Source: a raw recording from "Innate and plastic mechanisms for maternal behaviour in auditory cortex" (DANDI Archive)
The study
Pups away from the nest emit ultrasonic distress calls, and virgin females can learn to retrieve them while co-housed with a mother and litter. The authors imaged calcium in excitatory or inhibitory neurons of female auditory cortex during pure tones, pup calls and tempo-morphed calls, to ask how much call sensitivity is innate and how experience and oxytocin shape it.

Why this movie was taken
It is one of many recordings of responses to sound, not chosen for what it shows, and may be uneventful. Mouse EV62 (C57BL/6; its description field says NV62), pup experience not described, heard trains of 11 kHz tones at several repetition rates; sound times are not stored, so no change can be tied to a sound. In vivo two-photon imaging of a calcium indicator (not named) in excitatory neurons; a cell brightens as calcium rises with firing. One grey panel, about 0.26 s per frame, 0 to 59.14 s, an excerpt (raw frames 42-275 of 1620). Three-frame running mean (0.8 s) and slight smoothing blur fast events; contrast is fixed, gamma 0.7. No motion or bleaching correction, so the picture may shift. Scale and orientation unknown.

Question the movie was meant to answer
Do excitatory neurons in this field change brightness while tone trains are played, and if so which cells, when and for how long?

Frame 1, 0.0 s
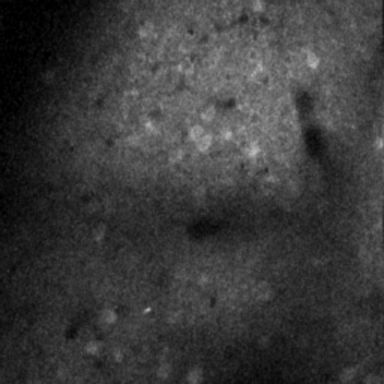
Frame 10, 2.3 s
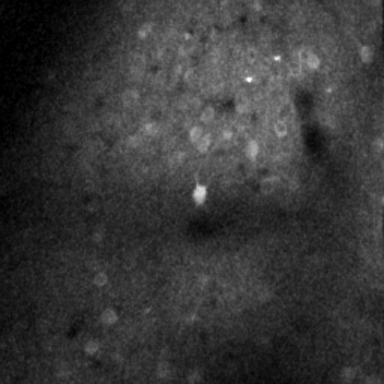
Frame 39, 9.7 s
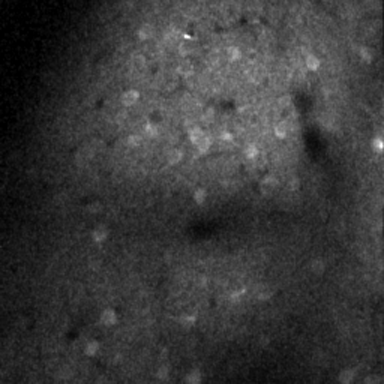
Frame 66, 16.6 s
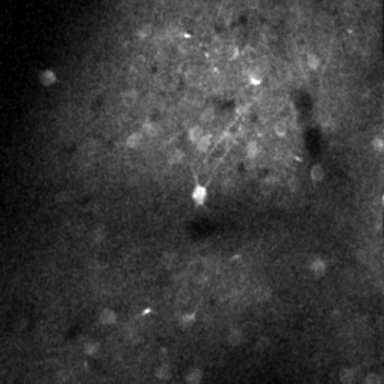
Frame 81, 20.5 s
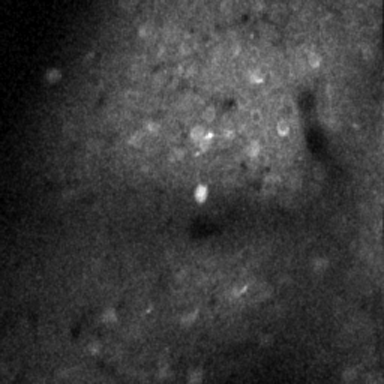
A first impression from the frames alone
Many activity events recur in other cells and in similar order about 31 s later. Seen: event times in the first half often have a counterpart 30-32 s later. The vessel cell rises near 1.8 and 32.8 s, and fills its long dendrites near 16.6 and 48.4 s. The ring-shaped neuron above the pair and the vessel cell's neighbour are lit near 3.3 and 34-35 s. The deep short process is bright near 6.7-8.4 and 38.7 s, and near 20.2 and 50.2 s. The far upper soma is bright near 8.4 and 38.7-40 s. A small lower soma is lit at 25.3-26.9 and 56.3-57.3 s, and the outlying upper soma at 16.6 and 47.1 s. Inference: this could be the hidden cycle of the tone-train protocol, a slow arousal rhythm, or replay of a spontaneous sequence. If it is the stimulus cycle, it offers a way to recover tone locking although sound times were not stored. Against it, several events lack a partner: the burster at 49.4 and 56.3 s, the vessel cell at 23.0, 37.9 and 44.3 s, and the upper soma at 6-8 s. With so many events, chance matches at a lag chosen afterwards are likely, and only two cycles fit in the excerpt.

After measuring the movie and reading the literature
The 31-second repeat of cell flashes is unproven
Five of seven named structures in a mouse's auditory cortex flash twice about 31 seconds apart, but 45 of 53 early flashes across all the cells have no such partner, and the repeat is not shown to exceed luck.

The test that would settle this, the remaining 1386 raw frames against the sound schedule, cannot be run here, and the tests that can be run do not show the repeat to exceed chance once all lags compete.

What is seen: cells in this field brighten once to several times in 59 s, as real focal rises. Five of the seven named structures have onset pairs 30.4 to 31.5 s apart, and four of seven have their best self-match there. The vessel cell and deep process prefer 21 and 42 s. Across all detected cells, 45 of 53 early events have no partner.

Of 152 lags, 31.2 s scores highest at all four thresholds, but the family-wise probability is 0.18-0.41, or 0.25 by event pairs. Uncorrected values of 0.011-0.063 use a lag picked from these data. Without the named cells the band is not significant (p 0.16). Planted repeats were found in 11 of 12 runs when 20% of cells took part, but in 5 of 12 at 11%, so a subset as small as the named group could be missed.

Fixing the lag beforehand, one of five other movies repeats it: the same mouse's pure-tone recording, p 0.011-0.019 at two thresholds, not at two stricter ones. The same mouse's 22 kHz trains do not (p 0.52-0.65). The five combined give p 0.08-0.38. This counts against pure chance, weakly, and I lowered that explanation accordingly.

The main alternative is hidden stimulus timing. Raw lengths fit 10.24 s trials (inference), and three make 30.7 s. Onset phases cluster at that period in 3 of 6 movies, though bursts of shared activity could do this too. Against it, the movies that cluster and those that peak near 31 s mostly differ, 10.24 s is not the preferred period here, and its multiples are not enhanced. The cause is untested. An arousal rhythm cannot be judged from two cycles.

Could processing produce it? The running mean blurs events over 0.8 s, making near-matches easier, but cannot create a 31 s lag. The excerpt matters more: only about 28 s of the movie can be paired at this lag, so few matches decide the score.

The paper could not be opened, and the record gives no trial interval. The nearest opened work reports that repeats of a sound recruit differing ensembles, so partial recurrence would be ordinary; chance repetition is a long-debated problem. Nothing new is established. I hold chance matching at 62% and stimulus timing at 27%. 'Not real' here means not shown to exceed chance, not shown to be absent.

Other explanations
1. Hidden stimulus timing, about 27%; untested as a cause because sound times are absent. Raw lengths fit 40-frame (10.24 s) trials: 1620 = 40x40+20, 2020 = 50x40+20, 1450 = 36x40+10 (inference; trial length is not stated); 31 s would be about three trials. For: with de-duplicated ROIs, onset phases at 40 frames cluster in 3 of 6 movies: this one (p 0.0007, phase 21), rec_15980614 (0.016, phase 16), rec_15980747 (0.024, phase 28.5); rec_15980614 has population power near 10 s (global p 0.017). Against: 3 of 6 do not cluster (p 0.20, 0.60, 0.94), including rec_15980613, the one other movie that peaks near 31 s, while rec_15980614 clusters but lacks the 31 s peak; the null shuffles cells independently, so ordinary population bursts can lower p; here 40 frames ranks 10th of 72 periods and power p is 0.24; multiples of 10.24 s are not enhanced (rank 13 of 44); best lag is 122 frames, not 120; five train types in fixed order would repeat every 51 s (inference).
2. Slow arousal rhythm, about 8%. No significant population period here (global p 0.49); two cycles cannot test it.
3. Replay of a spontaneous sequence, about 2%. Replay in 20% or more of cells would probably be detected.
4. Motion, focus or processing, about 1%. Sub-pixel shifts, focal events. The 0.8 s running mean widens coincidences but cannot make a 31 s lag.

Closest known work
Nearest: PMC12685297 (passages opened), two-photon imaging in mouse auditory cortex; states that repeats of one sound activate differing ensembles. Same: partial recurrence would be ordinary if sounds repeat. Differs: known sound times, holographic stimulation, no 31 s lag. What is left as new: nothing established.
PMC2599887 (passages opened): whether repeated cortical patterns exceed chance depends on the surrogate. Differs: intracellular patterns, millisecond scale.
PMC2214813 (passages opened): sparse sound responses in awake rat auditory cortex. Differs: electrophysiology, no recurrence.
PMC6458908 (abstract only): infraslow spiking and arousal in mouse prefrontal cortex.
PMC8387235 (passages opened): oxytocin and maternal behaviour with auditory-cortex recordings; passages read gave no two-photon trial timing.

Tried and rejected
Per-cell circular shift (best lag 31.0 s, 30-32 s p 0.047, global p 0.52) is a weak null, because shifting a cell hardly changes its own autocorrelation. Half-split with whole-movie normalisation (global p about 1) was biased against cells active in one half. Half-split with per-half normalisation (best lag 31.0-31.2 s at all five thresholds, 30-32 s p 0.009-0.057, global p 0.12-0.67) led to overlapping windows. A check's power test used the biased-free half-split (12/30 at 10%, 28/30 at 20%); a check repeats it for the headline test. A comb at 10.24 s gave nothing special. A dendrite-region ratio peaked at 35, 38 and 55-57 s, not at the claimed 16.6 and 48.4 s, because other processes cross that box; it neither supports nor refutes the dendrite claim.

